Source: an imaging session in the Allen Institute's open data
# Three beats for every picture: visual cortex in a mouse that sits still

A flashed picture gives the visual system two events, its appearance and its disappearance. In this mouse, primary visual cortex answered with three. About 350 ms after each picture had gone, with the screen plain grey, activity peaked again from the top of the imaged column to the bottom. Averaged over pictures, half of the upper neurons were more active at that moment than at any time while a repeated picture was on the screen. The third beat belonged to stillness, and three quarters of it vanished when the mouse moved even slightly.

The same column held a second surprise: a thin sheet of cells, concentrated at one imaging depth, that strongly signalled the disappearance of particular pictures. Through all this the cortex kept an almost flawless record of what was shown, while the mouse gradually stopped acting on it.

## The circuit and the experiment

Primary visual cortex receives the eye's signals through the thalamus, most densely in layer 4. Layer 4 drives layer 2/3 above it, and layer 5 below sends much of the output to the rest of the brain. Cortex also projects back to the thalamus, closing a loop whose behaviour depends on how alert the animal is.

The mouse was a female of nearly seven months. Her neurons, excitatory and inhibitory alike, carried the calcium indicator jGCaMP8s, tethered to ribosomes to concentrate it in cell bodies. A two-photon microscope followed 3,307 neurons, 10.7 times a second, in eight planes stacked through a column 400 µm wide. Activity is given as ΔF/F, the percentage change in a cell's fluorescence.

The planes fall into three groups: upper (50–157 µm deep), middle (192–229 µm) and deep (268–307 µm). From 118 to 229 µm, cell bodies were small and tightly packed, about 10.7 µm across. Deep ones were sparser and larger, about 12.5 µm. This looks like the passage from layer 2/3 through layer 4 to the top of layer 5. The nominal depths are shallow for those layers, however, so the assignment is a guess.

The mouse was at the training stage that brings natural pictures into a change-detection task. For an hour, one of eight pictures flashed for 250 ms every 750 ms, and licking when the picture changed earned water. Twenty changes brought water free, five at the start and the rest after runs of ten misses. Five minutes of grey screen came before and after, followed by ten showings of a 30-second film. She could stand or run on a wheel, and in the task she almost never ran. She was motionless and not licking for 55% of flashes. For another 14% she moved without licking, mostly rocking the wheel back and forth at about 1.3 cm/s.

## 1. The still cortex adds a beat of its own

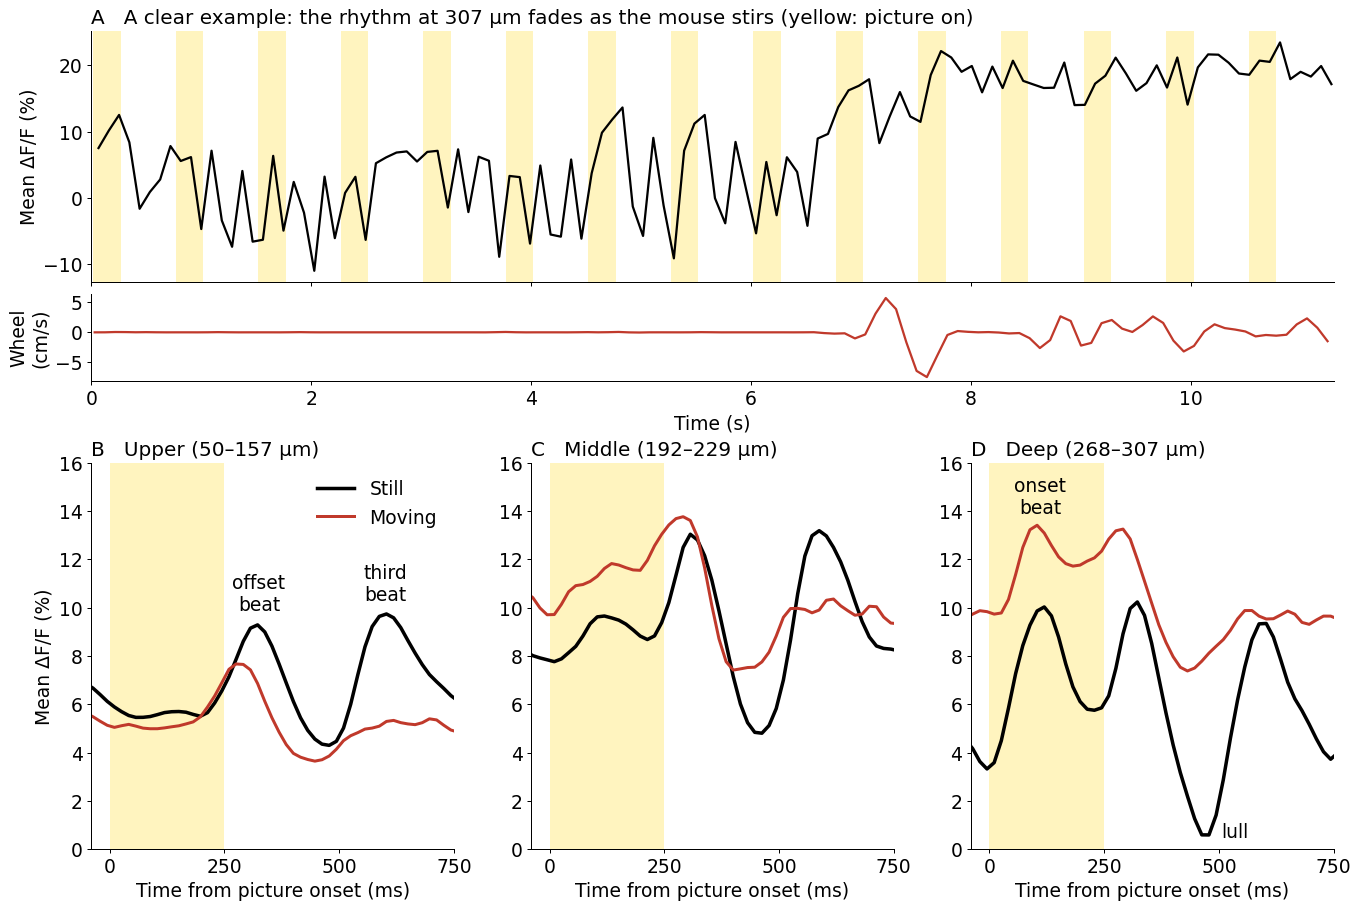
When the mouse was still, mean activity peaked about 120 ms after a repeated picture appeared, and again at 315 ms, just after it vanished. It sank into a lull at 465 ms and climbed to a third peak at 595 ms. Three beats in 750 ms make a rhythm of 4 Hz, which in the deepest plane was often visible without any averaging over flashes.

The climb from lull to third beat averaged 6.4% ΔF/F over all cells. Taken over all still flashes, it was significant in 77% of neurons, and in none when flash times were scrambled. It followed all eight pictures and lasted the whole hour, at 6.0–7.2% in each quarter. Deep cells gave three nearly equal beats. The upper population showed almost no onset beat, because the few cells that a repeated picture excited were balanced by calcium still fading from the previous third beat. Averaged over pictures, only about one upper cell in ten peaked during the picture, whereas 50% peaked on the third beat.

The third beat was only faintly an echo of the picture. Picture identity accounted for 63% of the repeatable pattern of onset responses, but for 13% of the third beat's pattern. Cells did beat somewhat harder after a picture that drove them than after others (7.9% against 5.6%). Mostly, though, the same cells joined in whatever had been shown.

The beat is unlikely to be optical, since it came while the screen was constant and the mouse still. The tissue around cell bodies shared it, but relative to resting brightness it was 1.4 times as large in the cells, and 73% of them kept it when the surrounding signal was subtracted in full. In the top plane, small bright specks that were not cell bodies changed by 0.2% relative to their surroundings, against 2.4% for cell bodies, although small objects deeper down, probably parts of cells, did beat.

The flash timing itself favours 4 Hz, since onset and offset are 250 ms apart. But short bouts of a similar rhythm arose during the film, which has no flashes. There, 3–5 Hz power in the deepest plane was about five times greater in stillness than during movement, while slower fluctuations grew threefold. The six strongest bouts ran at 2.8–4.1 Hz and fell at different points in the film. Stillness alone was not enough: on the grey screen, power was an eighth of that during the flashes.

Electrical recordings have shown a 3–6 Hz rhythm in the visual cortex of immobile mice, strongest in layer 4 and proposed as a counterpart of the primate alpha rhythm (Senzai and colleagues, 2019). Visual stimuli can evoke it (Einstein and colleagues, 2017), and it has been tied to the loop with the thalamus (Nestvogel and McCormick, 2022). The probable mechanism here is that each volley recruits inhibition, and that cells released from it fire together about a quarter of a second later. The task's timing would then push the loop at close to its natural frequency, an idea left untested because the timing never varied. Familiarity with a stimulus promotes similar oscillations (Gao and colleagues, 2021), but one session cannot show whether training built this one.

## 2. Slight movement breaks the rhythm and shifts activity downward

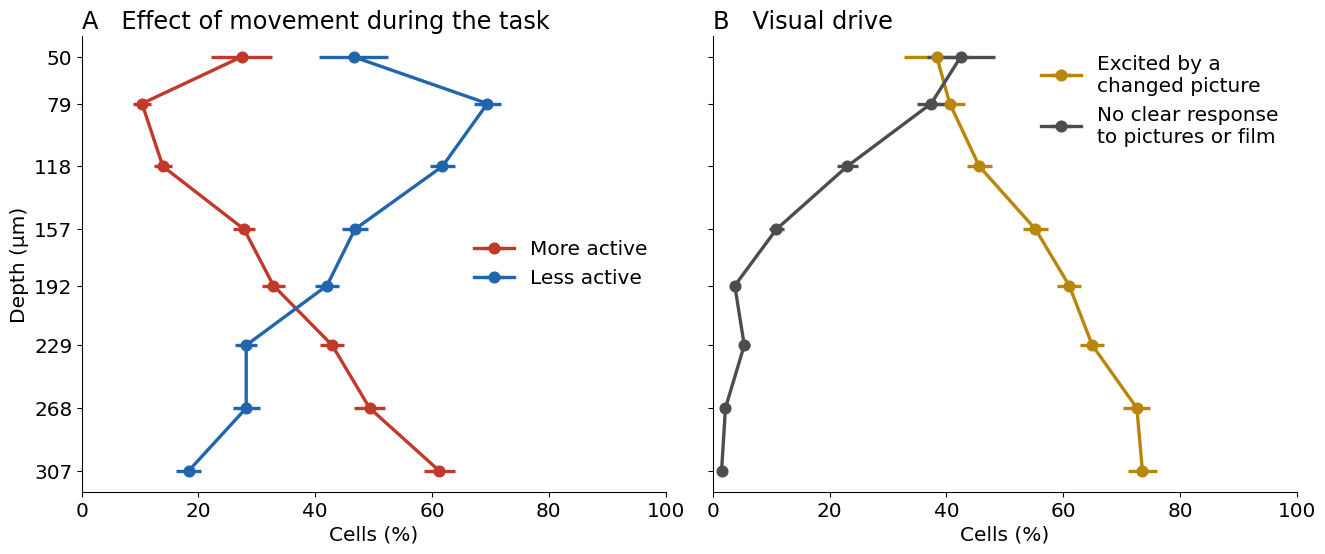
While the mouse rocked the wheel, the third beat fell from 6.4% to 1.6%, leaving a quarter of its size (95% interval, 21–30%). The contrast held for every picture and every quarter of the hour. Licking had an intermediate effect, leaving 4.0%. The switch was quick in both directions. The beat shrank on the first flash of a movement, regained about two thirds of its size within a second of stopping, and was nearly whole a second later.

Movement acted on the top and bottom of the column in opposite ways (panel A). It lowered average activity in 59% of upper cells and raised it in 19%. Among deep cells it raised 53% and lowered 22%. The balance reversed between 192 and 229 µm.

Much of this opposition follows from losing the rhythm. For upper cells the third beat was a surge of extra activity, and movement took it away, lowering their signal at that moment by 4.2% ΔF/F. For deep cells the rhythm was mainly a series of interruptions, and movement filled them in, raising their signal during the lull by 6.6%.

The split did not carry over to other settings. During about a minute of movement in front of the grey screen, upper cells were again suppressed but deep cells barely changed. During the film, all three groups became more active with movement. The mouse then travelled at about 5 cm/s, so either the screen or the kind of movement could explain the difference. Individual cells partly kept their preference for movement or rest across these settings (correlations of about 0.5).

Arousal is known to depolarise thalamic cells and move them from bursting to steady firing, which would end the lulls and the rebounds together. That is the likely cause, although pupil size was not available, and movement cannot be separated from the arousal that comes with it.

## 3. Weakly driven cells lie near the surface and still keep the beat

Visual drive grew steadily with depth (panel B above). A newly changed picture significantly excited 38% of cells at 50 µm and 74% at 307 µm, counting responses above 10% ΔF/F. Responses to gratings show a similar near doubling from layer 2 to layer 4 (O'Herron and colleagues, 2020).

In all, 455 neurons (14%) had no such response to any picture's onset or offset and no dependable response to the film. They made up 25% of upper cells, 6% of middle cells and 2% of deep cells. Poor imaging does not explain this, because the upper planes were the least noisy and the gradient remained among cells of matched noise. The total does depend on strictness: accepting even the faintest repeatable film response lowers it to 5%.

These cells were neither silent nor blind. Of the 455, 87% produced at least ten large calcium transients, 74% changed their activity with movement, and 61% joined the third beat. About half showed some weak dependence on which picture was being shown, and together such cells identified it on at least 60% of flashes, where guessing would give one in eight. A plausible reading is that superficial cells need a narrow combination of features to fire strongly, which eight pictures and one film often fail to supply, whereas the rhythm reaches them through widely shared connections.

## 4. A thin sheet of cells reports that a picture has gone

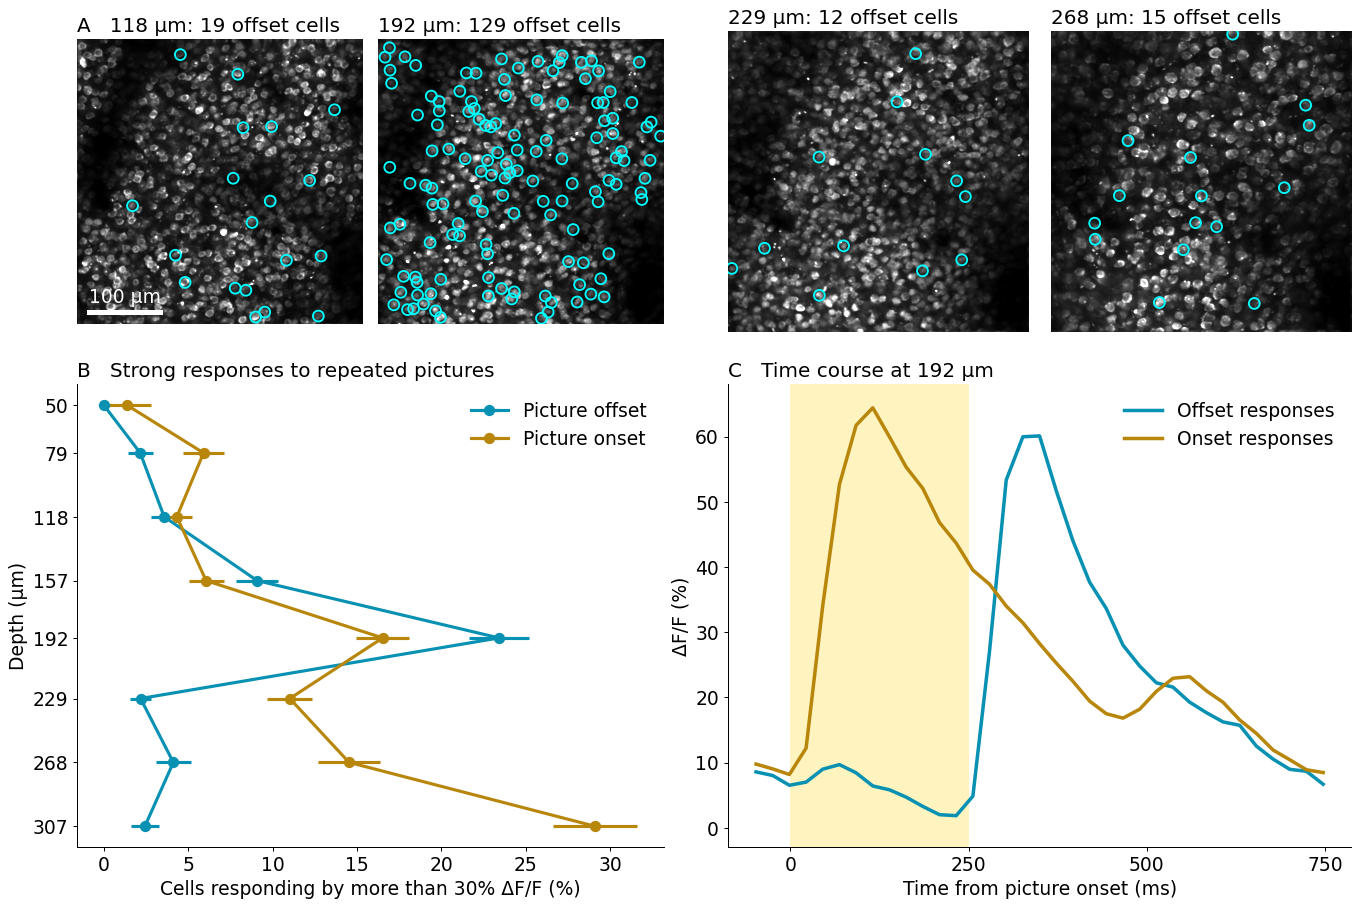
At 192 µm, 129 of 551 cells (23%) jumped by more than 30% ΔF/F when at least one of the pictures disappeared. In the next plane down, nominally 37 µm deeper, only 12 of 554 did (2%). The share was 9% at 157 µm and about 4% or less everywhere else, so one plane held just over half of all such cells. These offset cells, ringed in the figure, were spread across the whole field. Weaker offset responses, above 10%, occurred at every depth, in 57% of cells at 192 µm and 17–46% elsewhere.

The strong offset cells were selective. On separate trials from those used to choose it, a cell's best picture gave an offset response of 53%, against 14% for the other pictures. That best picture did not excite the cell while present. The downward slope during the picture (panel C) is mostly calcium fading from the previous offset response, and it was absent on a picture's first flash. Yet 65% of these cells responded to the onset of some picture, nearly always a different one.

The sheet was also the fastest part of the column. Its strong onset responses reached half height at about 50 ms, compared with 60 ms in the deepest plane and 80 ms at 229 µm. Its offset responses reached half height roughly 30 ms after the picture ended, although these times are uncertain by a few tens of milliseconds. The offset responses did not weaken with repetition, measuring 47% after the first flash and 55% after the fifth.

The sheet is not a by-product of the rhythm, since it remained during movement (19% of cells against 2% in the plane below). It also appeared in both halves of the hour, in uncorrected fluorescence and among cells of matched noise. The plane below had a speciality of its own. It had the largest third beat in the column, 10.7% against 4.5% at 192 µm.

The speed, and the preference for one picture's arrival and another's departure, suggest cells driven directly by the thalamus, which respond to a local brightening or darkening. For such a cell, removing a dark patch is much like presenting a bright one. The abrupt loss of strong offset responses one plane deeper could mark a functional subdivision of layer 4, or its lower border. Both ideas are guesses: receptive fields were not mapped, and a single plane samples the sheet.

## 5. Strong responses are few, and large events are rare

Although 61% of neurons responded to at least one changed picture, any given picture recruited only about one cell in six. Of the responders, 69% answered just one or two of the eight. The typical response was 25% ΔF/F, but 152 cells exceeded 100%, and the most active 5% of cells supplied 37% of the summed excitation for a picture.

Large transients, those at least three times a cell's noise, were rare. The median cell produced 2.9 a minute in the task, 2.5 on the grey screen and 4.2 during the film. A typical one reached about 94% ΔF/F and fell to half within 0.2 s, a time that largely reflects the indicator. They were somewhat clustered in time, with intervals 1.3 times as variable as those of a random process. They probably reflect bursts, with isolated spikes going uncounted.

Flashing pictures thus seem to have added little to the typical cell's output of large events. The comparison is rough, because the grey-screen rate was at least half as high again after the task as before it, and image brightness wandered by about 20% over the session. The pictures mainly determined which cells fired and when. This fits the established view that local inhibition keeps total activity within bounds while a few well-matched cells fire strongly.

## 6. Adaptation takes one flash and fades over a minute

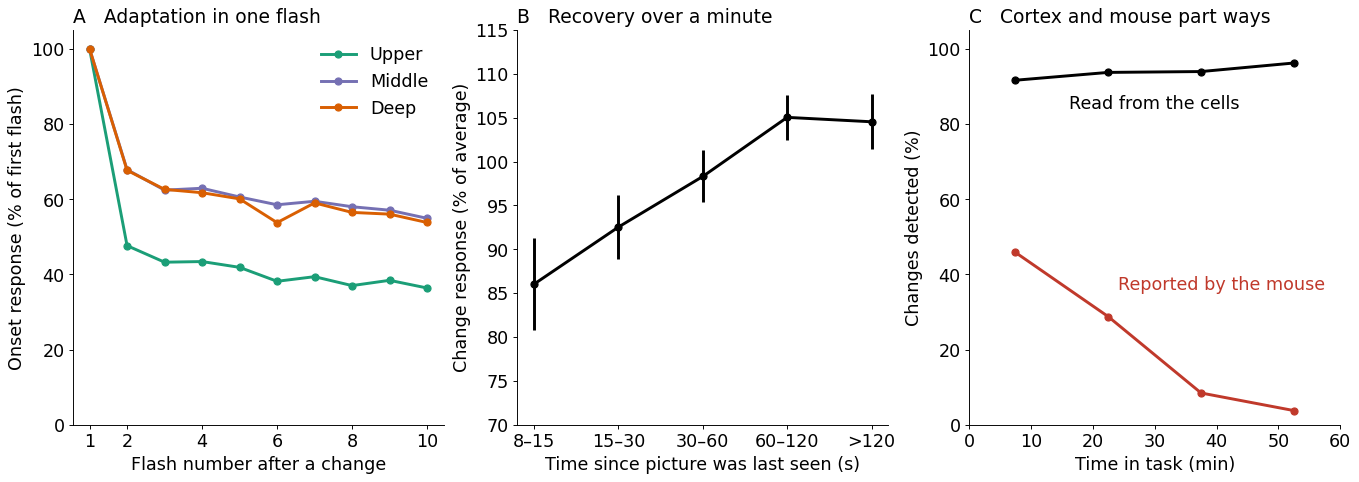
Most adaptation was complete by a picture's second flash. Responsive upper cells then gave 48% of their first response, and middle and deep cells gave 68%. By the fifth flash the values were 42% for upper cells and about 60% for the others. Much of that depth difference arises because the signal of upper cells lingered between flashes, leaving a higher starting point. Measured from the level before the change, the fifth response was 60% in upper, 64% in middle and 71% in deep cells.

Recovery was much slower. A picture returning after 8–15 s evoked 86% of the average change response, and one absent for more than a minute evoked 105%. The trend across 304 changes was modest but clear (rank correlation 0.22), and it survived allowance for movement and time in the session. The circuit therefore carries a trace of a picture for tens of seconds, even while another is being shown.

Little accumulated over the hour. Change responses in successive quarters were 110%, 95%, 99% and 100% of their average. Picture preferences in the first and last quarters correlated at 0.78, against 0.85 for equally large interleaved samples.

Depression of recently used synapses could produce the fast drop. The minute-long trace probably needs a slower process, at those synapses or in the cells' own excitability. Either way, adaptation could make a new picture stand out without any explicit comparison with the old one.

## 7. The cortex detects the changes that the mouse lets pass

The mouse licked in time for 55 of 291 changes, with a median delay of 430 ms. She could discriminate them: in the first quarter of an hour she reported 46% of changes, while beginning to lick on 11% of well-repeated flashes. By the last quarter she had almost stopped responding, and the figures were 4% and under 1%.

The cells showed no such decline (panel C above). A weighted sum of their activity in the first quarter second, tested on trials not used to set the weights, detected 94% of changes while mistaking 5% of repeats for changes. It caught 95% of the changes she reported and 94% of those she missed, and 96% in the final quarter. The picture's identity could be read from essentially every flash. The mean response was slightly larger on hits than misses (7.4% against 6.3%), a difference within chance once picture, time and movement were allowed for.

It is tempting to read the 4 Hz rhythm as a cortex that has stopped attending, especially as still, lick-free flashes rose from a third in the first quarter to about 70% in the last. But the third beat was already at full strength in still moments of the first quarter, when she performed best. A large beat before a change did not predict a miss. She reported 21% of the changes that arrived while she was still, and only 4% of the 40 or so that arrived while she was moving. Nor did the rhythm cost much information: 200 randomly chosen cells identified the picture on 96% of still flashes and 98% of moving ones, and 50 cells on 72% and 77%.

Her failures therefore probably arose beyond this column, from waning motivation or a weakly learned link between change and reward. She had not lost all interest in water, since she licked for every free drop, even in the last minute. In this one mouse on this one day, two things changed on different timescales. Stillness set the timing of cortical activity from second to second, and willingness to respond drained away over the hour. The cells' report of what was on the screen survived both.

